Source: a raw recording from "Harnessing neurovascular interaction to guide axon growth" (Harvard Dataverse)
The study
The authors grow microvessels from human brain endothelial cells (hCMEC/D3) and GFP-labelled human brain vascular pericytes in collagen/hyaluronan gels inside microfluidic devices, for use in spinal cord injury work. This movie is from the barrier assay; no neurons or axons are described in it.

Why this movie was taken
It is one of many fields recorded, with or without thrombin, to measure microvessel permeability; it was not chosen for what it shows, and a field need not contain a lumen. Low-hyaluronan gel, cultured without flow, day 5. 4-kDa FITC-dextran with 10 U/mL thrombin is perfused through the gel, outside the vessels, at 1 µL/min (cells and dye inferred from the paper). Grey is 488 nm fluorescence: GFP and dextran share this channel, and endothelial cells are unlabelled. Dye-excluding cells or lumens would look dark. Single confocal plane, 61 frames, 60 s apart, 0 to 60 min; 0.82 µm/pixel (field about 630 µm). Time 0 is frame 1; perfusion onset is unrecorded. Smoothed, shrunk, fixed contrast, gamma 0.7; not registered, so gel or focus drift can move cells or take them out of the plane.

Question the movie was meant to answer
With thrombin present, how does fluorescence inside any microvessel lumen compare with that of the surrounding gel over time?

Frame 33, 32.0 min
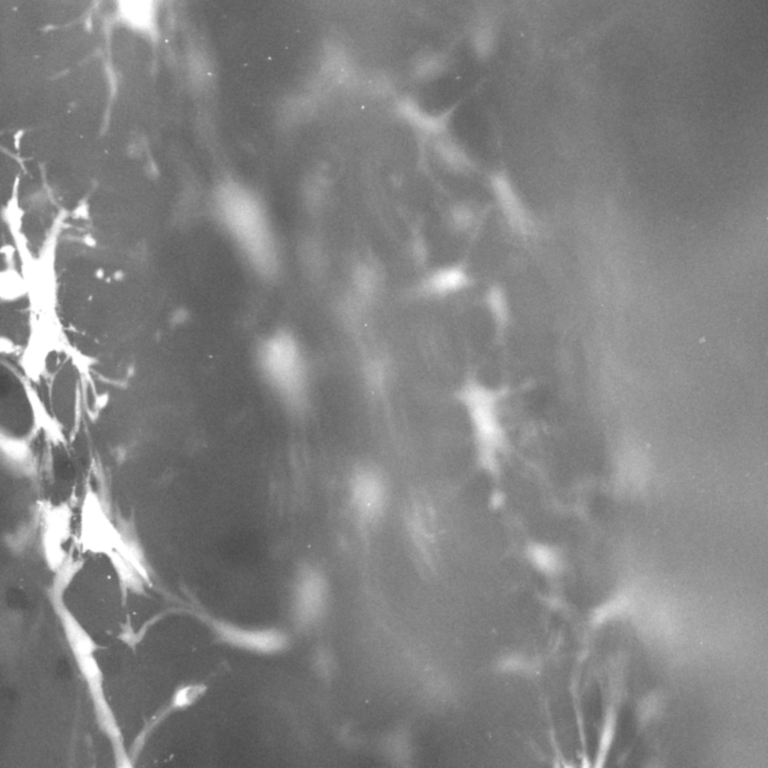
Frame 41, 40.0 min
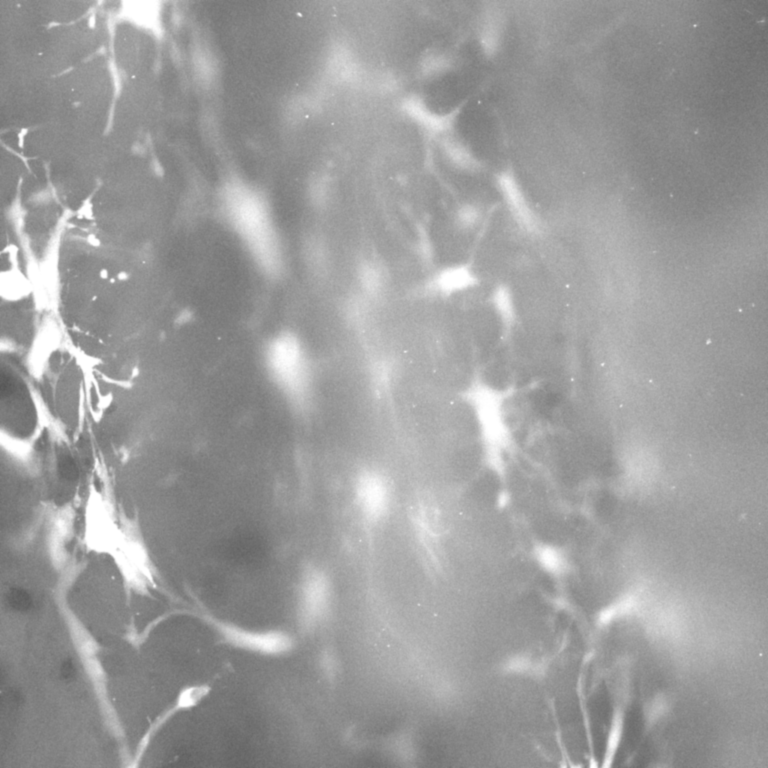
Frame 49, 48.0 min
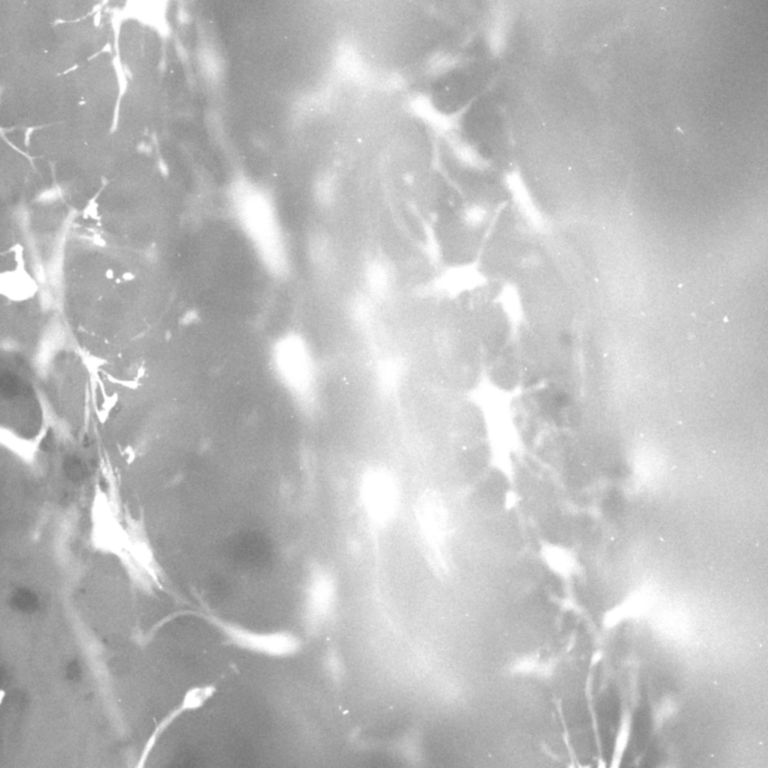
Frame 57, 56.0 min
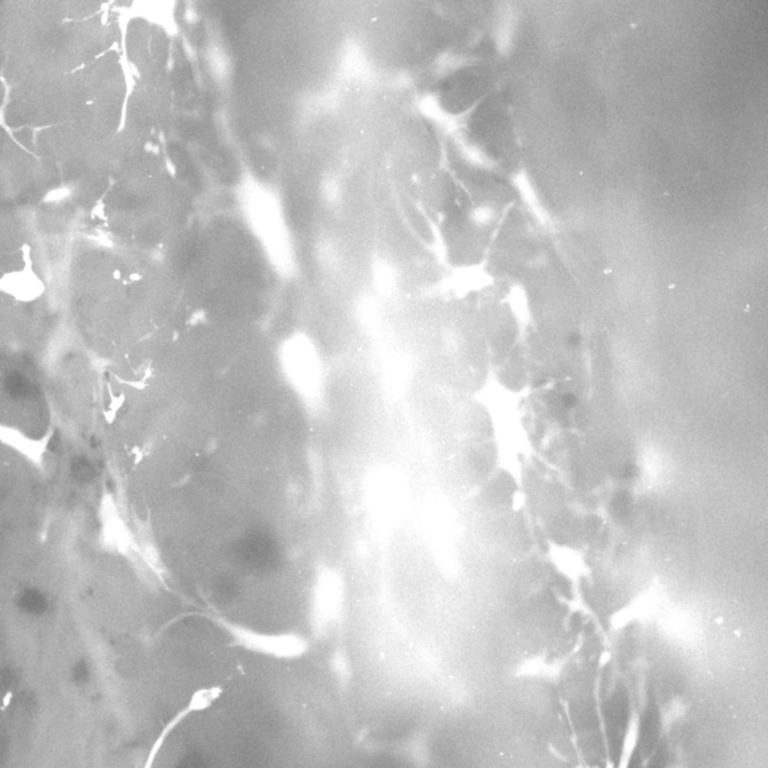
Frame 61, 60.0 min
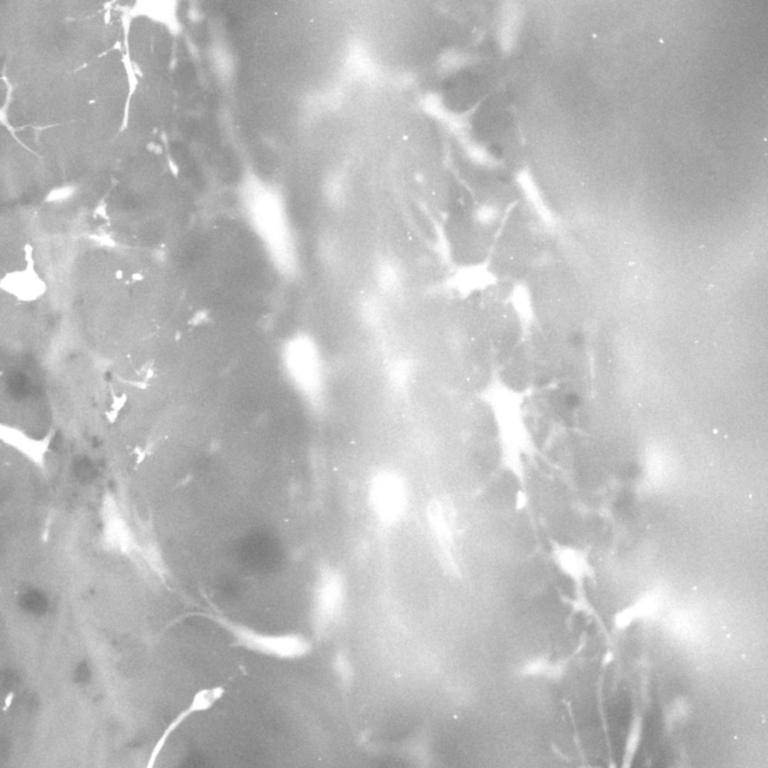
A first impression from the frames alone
The late glow fills a capsule-shaped compartment outlined by pericytes, possibly a wide dye-carrying channel or void. Seen: the two chains, the arch and the lower curve together enclose a region very roughly 100-170 µm wide and several hundred µm long. Its outline is already faintly visible at 0 min, before dye. From about 39 min it becomes the brightest part of the field, with a fairly abrupt edge on the side facing the cord. It peaks near 56 min and loses 12-16% by 60 min. Known: 4-kDa dextran moves quickly through open fluid. Inference: the pericytes may border a wide lumen, a loose gel seam or a fluid-filled tear that receives and loses dye faster than the surrounding gel. If it is a lumen, dye inside it at or above gel level would bear directly on the barrier question. Out-of-focus GFP is a serious alternative, but it does not easily explain the fast loss.

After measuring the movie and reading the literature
Bright zone is probably open fluid beside gel
In this one field, the glowing strip between the pericyte rows is probably part of a wide fluid-filled space at the edge of the gel, because small bright specks keep appearing and vanishing there but almost never inside the gel; it does not look like a closed compartment or a vessel lumen.

First, the limits. One field shows this glow, in one plane. Whether the space is closed above or below, and whether anything flows, cannot be tested here, and a speck-density step near the strip's left side speaks against a fully unbounded space.

The question was whether the bright strip between two pericyte rows is a compartment that fills with dye late and then loses it. The strip is real: at 56 min two of its three regions are the brightest measured, then fall about 16%. But it is already 1.6-1.7 times the dark band on its left at 9 min and stays near that, with a small gain after 39 min. It comes to dominate mainly because the right side, ahead at first, plateaus and dims. The overall pattern did change: early maps correlate only 0.33-0.53 with that at 56 min. The jump at 39-43 min is field-wide and weaker in three of three other fields of the device. The final loss belongs to a dim band that enters at upper right near 49 min and crosses the strip at 57-60 min. GFP objects dim with it in the last two minutes but not clearly over 57-61, so shadow, focus change and dye-poor fluid all remain open.

The most informative test was not brightness. Round one-frame specks number 964 in this field against 5 negative-polarity detections. With similar detection of synthetic specks, density is 90 per million pixel-frames in the strip and about 1 in two of two gel fields. One other movie, apparently at a gel edge, shows the same contrast. I infer mobile fluid. This supports the reader's fluid void, but not a closed capsule: specks are as dense above the arch, denser to the right, and present at the right chain. They fall 2.5-fold, not to zero, in the left band, so a partial left boundary is possible (18%); a broad, unenclosed space at the gel margin is favoured (65%). Field07, adjoining on the left, is gel-like with 11 of 12 specks at its right rim, so the margin lies between the GFP cord and the strip's left side.

It is too wide for a microvessel lumen (12-13 um in the paper). If the fluid reading is right, this region should not serve as the gel reference in a barrier measurement. The paper passages read do not mention it, and searches found no match. No projection or time averaging was used; smoothing, gamma and clipping make ratios approximate. Unexplained: the steady 1.6-fold excess, which speck density does not predict (rho 0.15). Interest is low, because a gel-margin space is a device matter.

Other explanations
1. Dye-carrying channel bounded, at least on the left, by pericytes (18%). For: the 2.5-fold speck step near the left side; the pre-dye outline; a small late gain over the left band (1.57 to 1.68). Against closure: specks above the arch, at and beyond the right chain; gradual dye edge.
2. Microvessel lumen (2%). Against: reported lumens are 12-13 um, vessels 200-250 um long; this zone is over 100 um wide and brighter than the left band throughout.
3. Out-of-focus GFP as main source (5%). For: blurred cells lie in the zone and drift towards focus. Against: dye-added signal correlates weakly with the pre-dye GFP map (r 0.03-0.19, f39-61). Some haze is likely.
4. Ordinary gel with uneven depth or illumination, specks being in a thin layer (10%). For: large-scale p95/p5 in four other fields is 1.4-2.35 against 1.66-1.82 here; left-band density is also well above gel. Against: speck density in the zone.
Late loss, cause open, about even. Optical shadow or focus change: bright unsaturated GFP objects dim with background at 59-61 (rho 0.44, slope 1.10 +/- 0.24) and 60-61 (rho 0.44); structured tiles at 57-61 rho 0.57, but tiles may include dye-outlined dark cells. Against: objects at 57-61 rho 0.12, slope -0.83 +/- 0.47; at 57-59 rho 0.16, slope -0.43 +/- 0.66; at 57-60 rho 0.25 but slope -1.19 +/- 0.60. Dye-poor fluid passing: fits fluid and brightening behind, does not predict GFP dimming.

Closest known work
Nearest opened: PMC6379421, the same assay; it reports lumen exclusion and its loss with thrombin, and nothing found on fluid spaces. PMC7231304 (passages opened): syringe-pump flow is unstable at low rate, a possible cause of the f39-43 step; no gel or cells. PMC6702460 (passages opened): cell-driven collagen gel contraction after the gel is freed from the well wall, a possible route to a cleft; it does not show spontaneous detachment under perfusion. PMC7765499 (abstract only): confining gels in devices is a known difficulty. What is left as new is only the description that this field contains a speck-bearing fluid region beside GFP pericytes; that is a device matter, not new biology.

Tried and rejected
Late onset specific to the zone: mostly rejected by the ratio to the left band, though early patterns correlate weakly with f57. Sharp boundary in dye: rejected in one row band. Loss specific to the zone: rejected. GFP haze as main source: weak correlation. First speck detector could follow brightness noise, so it was redone with local noise and negative-polarity control and synthetic injection at one size and brightness, in three movies only; field16 was not injection-tested. Optical-shadow test: mixed, left open. Processing: no projection or averaging over time, but the movie is one plane, smoothed, shrunk, 8-bit, with gamma undone on the stated 0.7 and zero offset assumed, so ratios are approximate; clipping is up to 2.8% of the field and lies partly in the zone at f57, so peak and loss may be understated. Smoothing applies to all fields and would not make one-frame specks in one region only; a thin plane cannot show whether the space is closed above or below. Literature searches: no direct match.

